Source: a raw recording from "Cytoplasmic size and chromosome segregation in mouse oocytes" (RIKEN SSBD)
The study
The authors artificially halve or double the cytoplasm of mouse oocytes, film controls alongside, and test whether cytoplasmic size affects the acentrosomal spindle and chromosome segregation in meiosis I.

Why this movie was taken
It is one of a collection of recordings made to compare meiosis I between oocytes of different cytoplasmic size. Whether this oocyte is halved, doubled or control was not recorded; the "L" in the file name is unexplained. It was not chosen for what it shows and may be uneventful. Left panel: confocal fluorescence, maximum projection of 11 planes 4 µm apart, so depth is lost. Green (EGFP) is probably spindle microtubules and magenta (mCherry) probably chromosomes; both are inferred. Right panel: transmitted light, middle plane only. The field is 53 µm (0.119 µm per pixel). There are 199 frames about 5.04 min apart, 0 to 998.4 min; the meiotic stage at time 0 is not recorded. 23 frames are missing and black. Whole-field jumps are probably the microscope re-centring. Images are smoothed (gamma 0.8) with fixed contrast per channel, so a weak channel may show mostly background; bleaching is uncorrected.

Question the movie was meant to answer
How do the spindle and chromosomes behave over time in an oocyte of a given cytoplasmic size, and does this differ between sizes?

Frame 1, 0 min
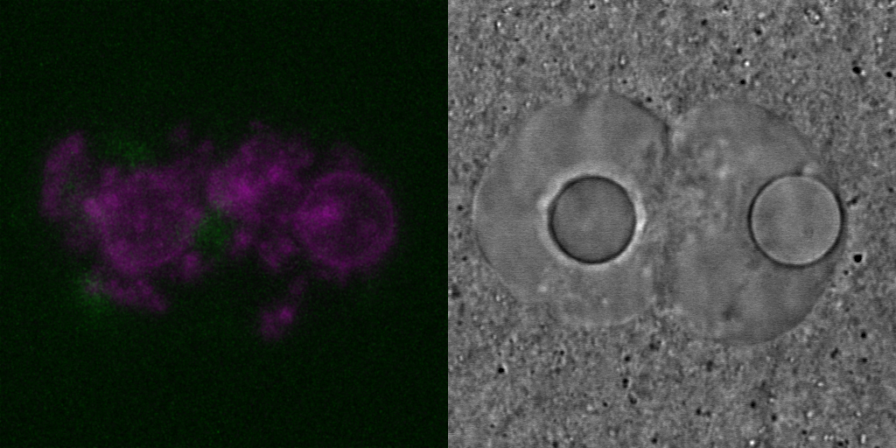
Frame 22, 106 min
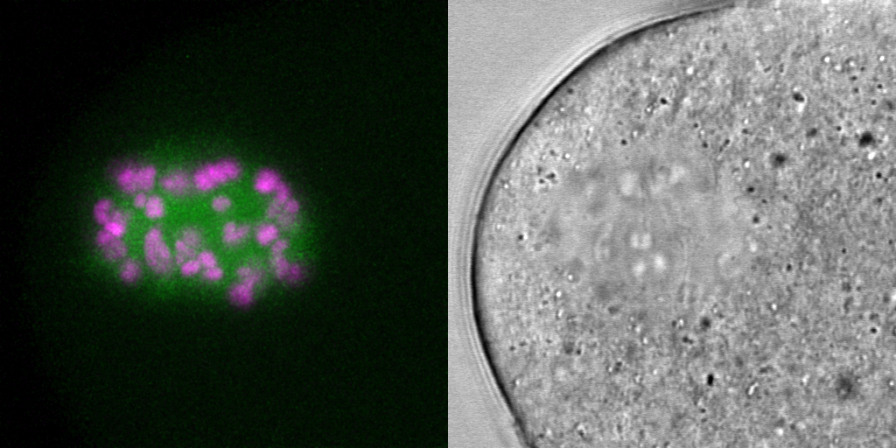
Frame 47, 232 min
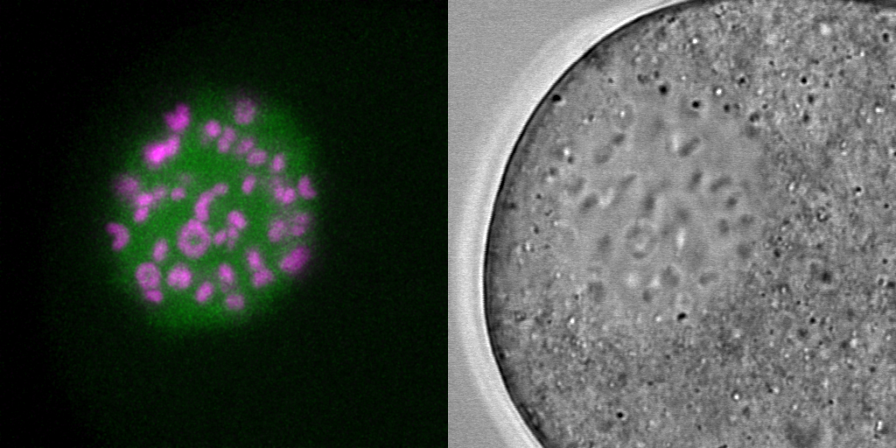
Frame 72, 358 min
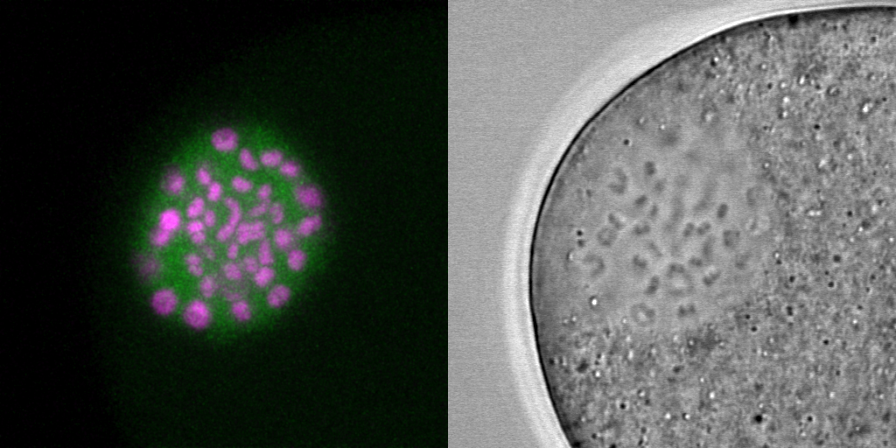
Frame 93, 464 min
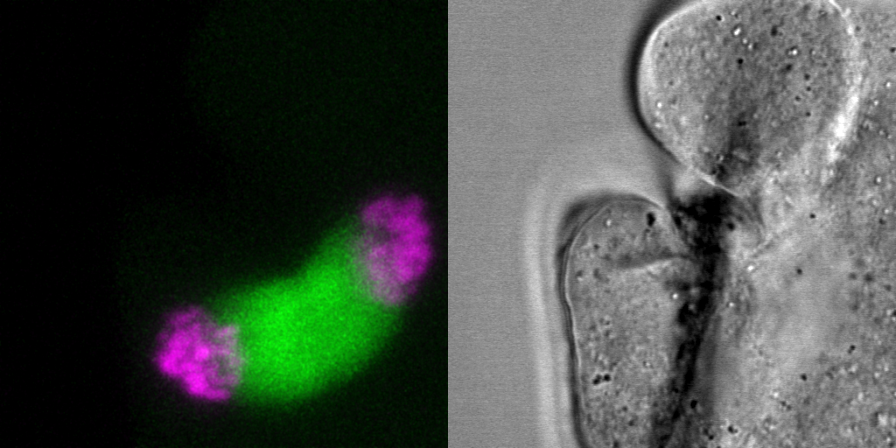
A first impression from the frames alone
Two nuclei feed one bipolar spindle carrying about 40 chromosome bodies. Seen: two germinal vesicles, then one chromosome cluster, one microtubule mass and one bipolar spindle, with about 40 bodies instead of the usual 20 bivalents. Inference: nearby chromatin masses pool their microtubules before poles are sorted, so spindle number is set by chromatin proximity and not by chromosome sets. If the cell is fused, chromosome number may have doubled with cytoplasm, which matters for any size comparison. The treatment is not recorded.

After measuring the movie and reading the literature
Two egg nuclei build one large spindle
In one filmed mouse egg cell, two touching nuclei broke down together, their chromosomes (about forty bodies instead of the usual twenty) gathered around one main microtubule mass, and a single large spindle divided them once into two roughly equal groups.

This is one oocyte (1 of 1). The tests that would settle the cause, namely 3D stacks, kinetochore counts and fusions with nuclei held apart, cannot be run here.

The oocyte begins with two germinal vesicles pressed together. By frame 10 their chromatin is one compact cluster. Later end-on views hold a median of 43 bodies, against 18 and 19 in the two control cells in which a single nucleus was also seen (L45, L3), and 21 in a third cell whose nucleus was not. The number shifts with settings (35-52) but stays near double, as does chromatin area. About 40 bodies return in the oocyte after division. Both sets therefore entered one meiosis I.

They used one functional spindle. From frame 18 the green body is nearly convex, and anaphase gives two masses joined by one central spindle, not four. Projection could hide two bundled arrays, and overlap could alter counts, but it would lower them rather than create forty bodies; two separate spindles are unlikely.

The cell is probably a fusion. Early edge fits near 87 µm suggest doubled volume against about 71 µm in L3, but on short arcs, and later fits are smaller. The treatment is not recorded, and whether such cells entered the size comparison is unknown.

The proposed mechanism is only partly supported. Two chromatin-centred arrays that pool later were not seen. Before breakdown, green foci give way to a sheet where the nuclei touch, with 92-100% of detectable signal in frames 4-7. After breakdown one irregular mass dominates, most growth comes after chromatin merges, and satellites appear at frames 12-13. Controls are also irregular early on, and the single nucleus of L3 also joins its foci, so the sheet may be ordinary perinuclear microtubules held in a narrow gap. Frames 9 and 11 are missing, which leaves room for a brief two-array step. One cell at one distance cannot show that proximity, rather than a shared cytoplasm, sets spindle number.

The nearest paper opened, on bovine zygotes, already reports that nearby pronuclei merge their spindles and distant ones do not. Fused blastomeres with 80 chromosomes have also been filmed. The source abstract does not mention two nuclei, and the paper itself could not be read. Older work on fused or giant oocytes may lie outside this search. What remains as new is a live two-nucleus meiosis I and the sheet at the contact face, seen once.

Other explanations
1. Twenty bivalents overcounted, or split: against, two GVs, twofold area and count against L45 and L3, about 40 bodies again after division; for, counts vary 35-52 with settings. 0.03.
2. Two wholly separate spindles overlapping in projection: against, convex body through 89 frames of turning and division, both GVs in one focal plane, anaphase with two masses, not four. 0.03. Two tightly bundled arrays acting as one: not testable in projection, and 75% of bovine metaphases cannot be scored either. 0.2.
3. Naturally binucleate giant oocyte: looks the same; experimental doubling makes fusion likelier. 0.1.
4. Any two nuclei in one oocyte would give one spindle, whatever the distance: one cell cannot exclude it. 0.3.
5. The green sheet is ordinary perinuclear microtubules confined by the gap: for, single-nucleus L3 also goes from two regions to one joined region up to about 30 µm long and L45 has a single focus, so joining is not special to two nuclei, and the gap may be seen edge-on. Against, its narrow shape (aspect ratio 4.2-6.6 against 1.1-3.3 in controls) and loss of the outer foci. 0.4.

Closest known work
Nearest: PMC8563290 (opened, passages). Bovine zygotes form two spindles round two pronuclei; close ones align and merge into apparently one, distant ones stay two; it reports the same dual assembly in mouse zygotes. Same: two nuclei in one cell, distance linked to merging. Differs: mitosis, separate arrays first; here meiosis I, no two comparable arrays seen at 5-min sampling. What is left as new: a live two-GV meiosis I example and the green sheet at the contact face.
PMC4757572 (opened, passages): fused mouse two-cell blastomeres with 80 chromosomes; one spindle length measured per cell, not significantly longer than intact. Same: fusion doubling chromosomes. Differs: mitosis, merging not examined.
PMC7253481 (opened, passages): same laboratory, GV oocyte fused to MII oocyte, bipolar spindle round MI chromosomes in 10 of 10. Same: oocyte fusion. Differs: not two GVs.
PMC12800424 (opened, passages): two MII oocytes electrofused; stage and question differ.
PMC4728387 (abstract only): mouse-pig GV exchange, one nucleus.

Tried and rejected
My earlier statement of a single green mass at all times after breakdown is withdrawn: frames 12-13 have satellites and frame 8 splits at some settings. My earlier use of three single-nucleus controls is cut to two, because L15 changes cell. Coalescence of foci as special to two nuclei is rejected, since L3 does it too. Late cell-size fits (57-68 µm) follow only the end over the spindle, but they disagree with 87 µm and so size is only suggestive. Three nucleolus distances failed. Brightness not compared between movies (display scaling). No longer division I is claimed: breakdown to anaphase about 80 frames here, about 82 in L45, about 93 in L3. L3's spindle reaches 460 µm2 at frame 30, overlapping the main movie's 393-547 µm2, so spindle size alone does not separate them. Region counts in L45 frames 3-5 are background noise and were not used.

